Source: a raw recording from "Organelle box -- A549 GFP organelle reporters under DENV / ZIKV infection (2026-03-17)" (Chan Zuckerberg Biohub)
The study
Live A549 human lung adenocarcinoma cells, each well carrying one GFP organelle marker, were imaged in 3D on a spinning-disk confocal every 6 hours, in two uninfected wells, one Dengue-virus well and one Zika-virus well.

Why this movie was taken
It is one of 18 uninfected control fields with this marker (wells A1 and B1; this one is B1), made for comparison with the 9 Dengue and 8 Zika fields. Nobody chose it for what it shows. Left panel: GFP-tagged NPM1, a nucleolus marker, in grey, as a maximum projection that may not span the cells' whole depth; gamma 0.7, and the brightest parts can saturate. Right panel: label-free phase of the same field, one plane, reconstructed from brightfield. Five frames, at 0, 6, 12, 18 and 24 h after the first frame; 0.353 µm per pixel, with fluorescence reduced in size. Cells can move, divide or detach unseen between frames. Bleaching, drift and focus are not corrected. Fields of one well may overlap and are not independent replicates.

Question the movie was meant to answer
In uninfected cells, what do the NPM1 signal and the cells' shape and number do over 24 h, as a baseline for the infected wells?

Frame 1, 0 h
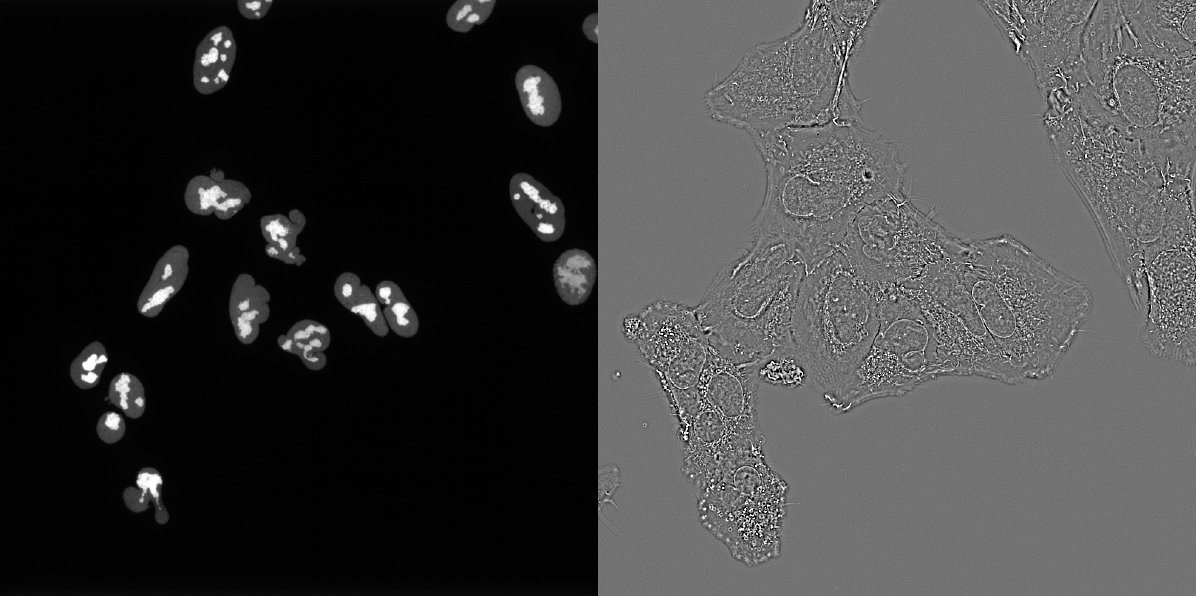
These A549 lung carcinoma cells are in interphase and making ribosomes, as their nucleoli show. NPM1 is a pentameric, RNA-binding chaperone that helps form the nucleolus's outer granular component, where ribosomal subunits are assembled. It exchanges constantly with a dilute nucleoplasmic pool. Both pools are visible here, as bright, irregular nucleoli within dimmer nuclei, with almost no signal in the cytoplasm. In other work, NPM1 leaves nucleoli when rRNA transcription is blocked and disperses at mitosis, so its distribution reports both nucleolar stress and the cell cycle. This uninfected well asks how much it varies without virus.

The cells lie flat in cohesive islands, with thin spread margins facing open substrate into which they can grow. Nuclei are already diverse: some are smooth ovals, while several in the central island are lobed, pinched or budded, and their nucleoli bend into the lobes. Faulty chromosome segregation or a weak lamina could cause this in an aneuploid line; infection is not the explanation here. One nucleus at the far side has dimmer, mottled nucleoli with little contrast against the nucleoplasm, perhaps because it is entering mitosis, though a single frame cannot settle that. A compact, granular body beside the central island has no matching NPM1 signal and is probably a dead cell or its remnant.

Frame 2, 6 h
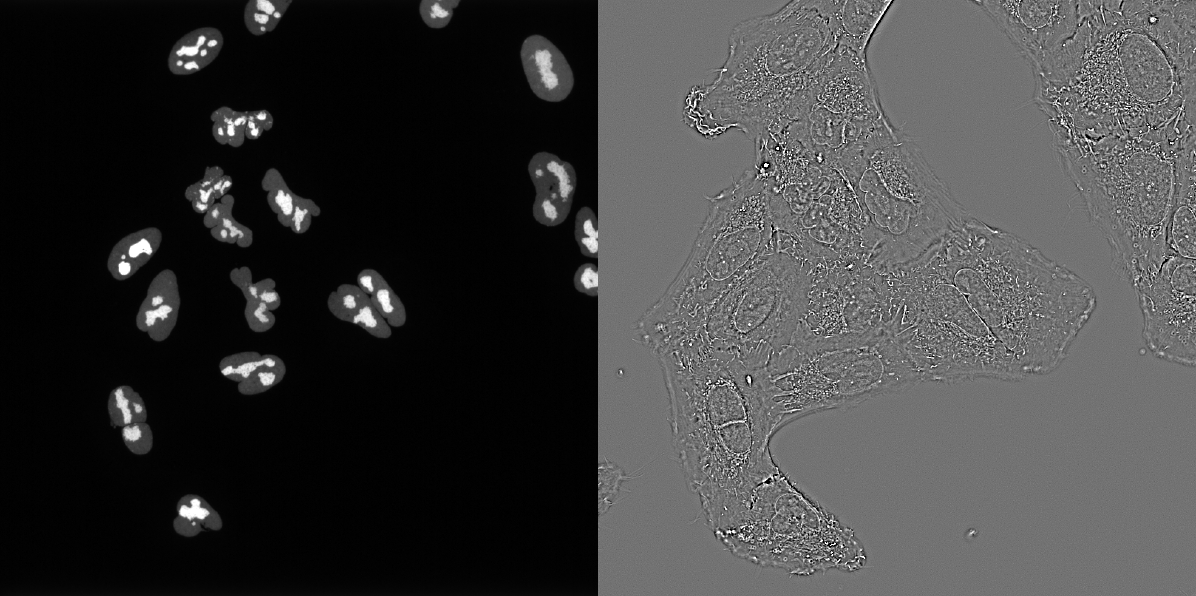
The cells keep making ribosomes while they move, and at least one has probably divided. Two small nuclei with bright nucleoli now lie at the far edge, near where the dim, mottled nucleus was. This supports the earlier guess of a cell near mitosis, because NPM1 regathers as daughters rebuild nucleoli, though division was not seen and migration into view is possible. The central island also holds about two more nuclei, from division or lobed nuclei separating.

Lobed shapes are not fixed: the lowest cell's nucleus has drawn in its long lobes and its nucleolus is compact again, probably as cytoskeletal forces on a deformable envelope shifted. That cell has advanced into open substrate, and the smoothly concave island edges suggest tension. Two large nuclei across the gap have dimmer nucleoli, perhaps from cell-cycle change or flattening; brighter neighbours argue against uniform bleaching. The granular body has gone, probably detached.

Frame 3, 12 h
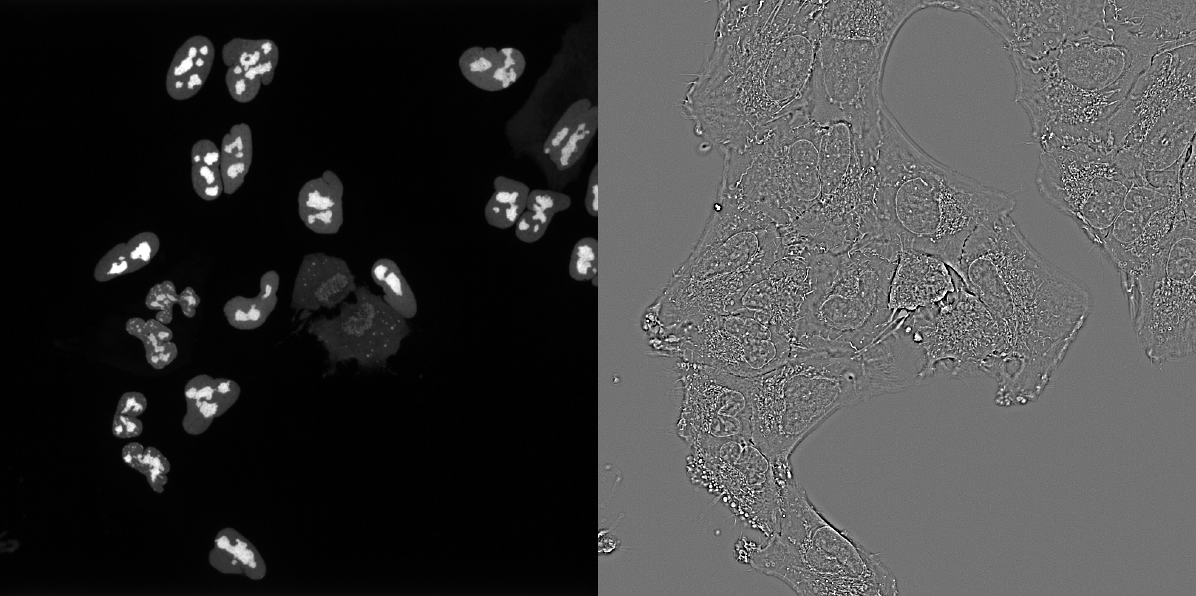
One cell in the central island is finishing division, which gives the clearest mitosis so far. Two adjoining cells have no bright nucleoli. Their NPM1 has spread through the cytoplasm, with scattered small foci, while a grainy patch in each probably marks NPM1 coating the chromosomes, a known place for it in mitosis (PMC4032110). The parallel patches, ragged cleft and thin retraction fibres fit telophase. In other work, CDK1 phosphorylates NPM1 in mitosis, and cytoplasmic foci hold nucleolar material until daughters rebuild nucleoli. The mother was probably one of the two nuclei abutting here at 6 h; the other remains, with intact nucleoli.

A second pair is probably a little further on. Near the island's left tip, two adjacent lobed nuclei have small, speckled nucleoli and a trace of cytoplasmic NPM1, as expected of daughters importing it back, and one fewer large nucleus lies here than at 6 h.

Across the gap, two smaller nuclei lie where one indented nucleus was, probably another division. A neighbour has cytoplasmic NPM1 despite compact nucleoli and a large nucleus. Its nuclear NPM1 is below its neighbours', so higher expression is unlikely; a leaky envelope is one guess. The islands now join along the gap's upper edge, and the lowest cell has advanced further. As a baseline, uninfected cells can disperse NPM1 simply by dividing.

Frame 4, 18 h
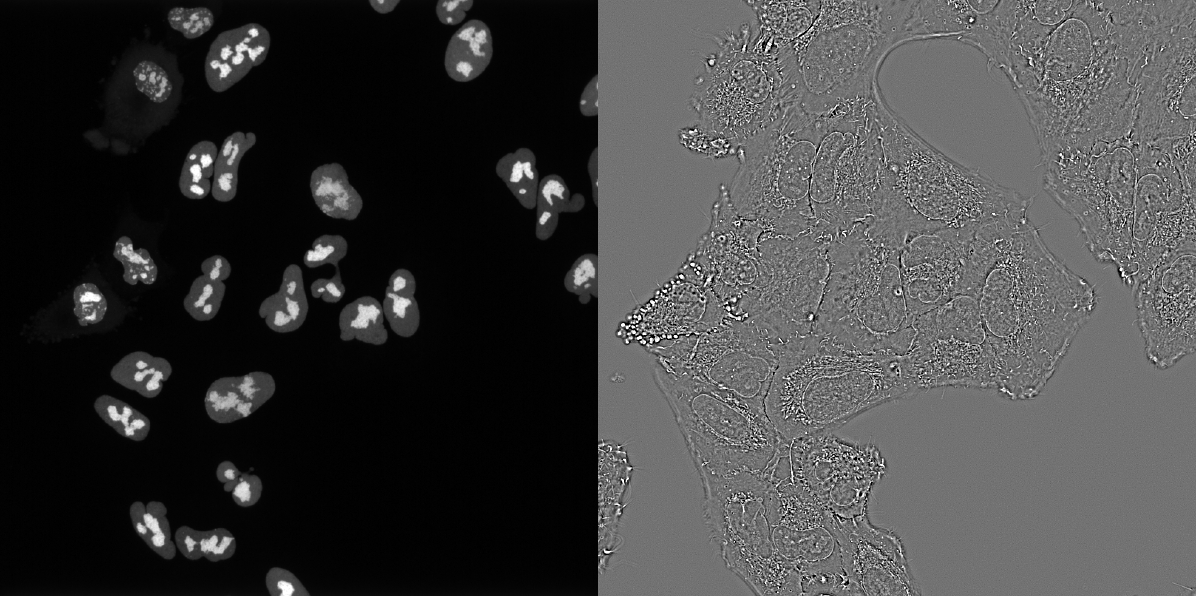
The dividing cell has completed mitosis: neither dispersed daughter remains, and their area now holds interphase nuclei with compact nucleoli, so NPM1 regathered within 6 h. Two small nuclear bodies here share a thin NPM1-containing strand. Together they hold about as much NPM1 as one neighbouring nucleus, so they are probably one daughter's nucleus drawn out into two, although a chromatin bridge remains possible. Either way, imperfect segregation could produce some of the lobed nuclei.

Two further pairs have probably just left mitosis. At the upper left, where no nucleus lay at 12 h, a cell with cytoplasmic NPM1 and many small nucleoli lies near another small mottled nucleus; its ragged, blebbed margin fits a daughter respreading, though stress is not excluded. At the island's left tip, two small speckled nuclei sit in cells with cytoplasmic NPM1, one edged with bright granules or blebs. This pair is smaller and has more cytoplasmic NPM1 than the mottled pair nearby at 12 h, so it is more likely a new division, perhaps of the bright nucleus then beside that pair, than a slow recovery.

Two central-island nuclei now have paler, ragged nucleoli, perhaps before mitosis or through flattening. Lower down, a nucleus has small buds or micronuclei. More nuclei are in view, from division and probably immigration, while the gap stays open.

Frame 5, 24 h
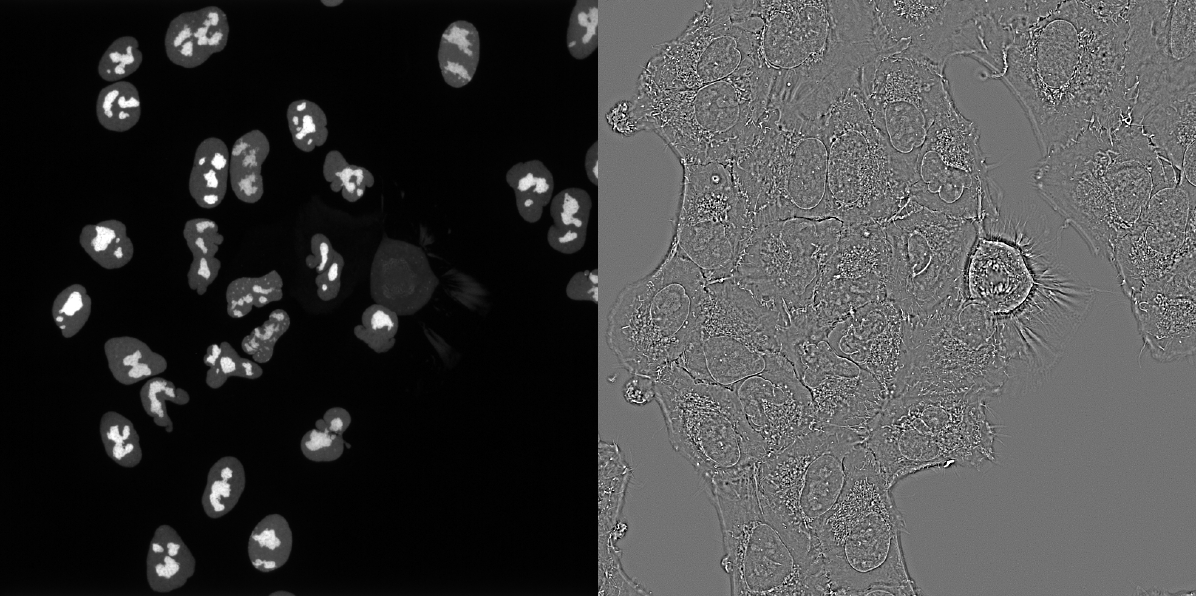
One cell at the central island's free edge is now in mitosis. It has rounded up, keeping a fan of retraction fibres, and has dispersed its NPM1 through the cytoplasm, leaving only a faint central patch that is probably chromosome-associated. It was probably the two-lobed nucleus there at 18 h, so lobing does not prevent mitotic entry.

The upper of the two pale, ragged nuclei has apparently been replaced by a pair, which supports the premitotic guess. The lower one is gone too, and four smaller nuclei now occupy its area and that of a neighbour, so both probably divided. Two of the four have many small NPM1 foci, typical of daughters rebuilding nucleoli, but which parent they came from is unclear. Across the gap, one large nucleus has dimmed gradually since 0 h without dividing, so pale nucleoli alone do not mark mitosis.

Both mottled pairs, at the upper left and left tip, now have compact, bright nucleoli and no evident cytoplasmic NPM1, as expected after mitotic exit. The strand-linked bodies probably now form one lobed nucleus. Its cell has gained faint cytoplasmic NPM1 although its nucleoli are compact; a brief rupture of the strained envelope is a guess, as cytoskeletal compression does this in other cells (PMC8657813). The budded nucleus keeps its fragments. As a baseline, uninfected cells multiply and reversibly disperse NPM1, while abnormal nuclear shapes remain common.

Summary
Uninfected A549 cells keep assembling ribosomes, with NPM1 concentrated in nucleoli and a dimmer pool in the nucleoplasm. Division interrupts this reversibly. At 0 h every nucleus in view held nucleoli, although one was dim and mottled; by 6 h two small nuclei lay near its place. At 12 h two adjoining cells in telophase had NPM1 dispersed through the cytoplasm, with small foci and grainy, probably chromosome-associated patches. By 18 h that area held only interphase nuclei with compact nucleoli, so NPM1 regathered within 6 h. Pairs of speckled nuclei with faint cytoplasmic NPM1, probably just out of mitosis, appeared near the left tip at 12 h and at the left tip and upper left at 18 h; the 18 h pairs were compact at 24 h. By then another cell had rounded up with dispersed NPM1 and retraction fibres. The islands meanwhile crept into open substrate and partly joined, and nuclei in view rose from roughly 18 to 31, through division and probably immigration. Lobed and budded nuclei persisted throughout, with nucleoli following their shape.

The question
The movie answers partly. Most uninfected cells keep bright nucleoli from 0 to 24 h; median nucleolar brightness slips by only about a tenth, with no field-wide dispersal. Dispersed NPM1 appears clearly in dividing cells (12 and 24 h), and fainter cytoplasmic NPM1 in probable new daughters (12 and 18 h). Two cells with compact nucleoli also had cytoplasmic NPM1 (12 and 24 h), so cytoplasmic signal alone need not mean infection. Cells stay mostly flat and cohesive, rounding for mitosis, and the number of nuclei in view rises in every frame. The count is approximate: lobes can look like separate nuclei, and cells cross the field edge. Six-hour gaps hide most divisions, deaths and migration, and one field cannot give the baseline's spread or any comparison with virus.

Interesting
1. Paler, ragged nucleoli may precede division. The mottled nucleus at 0 h and one pale nucleus at 18 h were each apparently followed by a pair, and the second pale nucleus at 18 h probably was too. In another uninfected field a large pale nucleus was likewise followed by two. Against this, one nucleus across the gap dimmed gradually over 24 h without dividing, so paleness is not specific. Confidence is moderate to low, since lineages were not followed. Imaging every 10 minutes with a FUCCI or PCNA reporter would test it.

2. Speckled nucleoli with faint cytoplasmic NPM1, in adjacent pairs, may mark the first hours after mitosis. Such pairs appeared in this and two other uninfected fields, and those here at 18 h were compact 6 h later. The left-tip pairs at 12 and 18 h are more likely two divisions than one slow recovery, because the later pair was smaller and had more cytoplasmic NPM1. Confidence is moderate. Tracking from anaphase, with a stain for nascent rRNA, would time the recovery and separate it from stress.

3. Lobed nuclei may arise in part from faulty segregation, and they appear compatible with further division. The strand-linked bodies at 18 h, probably one daughter's nucleus, and the probable two-lobed precursor of the mitotic cell at 24 h suggest this. The strand-linked cell then gained faint cytoplasmic NPM1 by 24 h, perhaps through a leak in a strained envelope. Confidence is high that lobing is common, low for its cause and for a leak. H2B, lamin and NLS reporters, followed through successive divisions, would show whether bridges precede lobes and whether lobed nuclei leak.

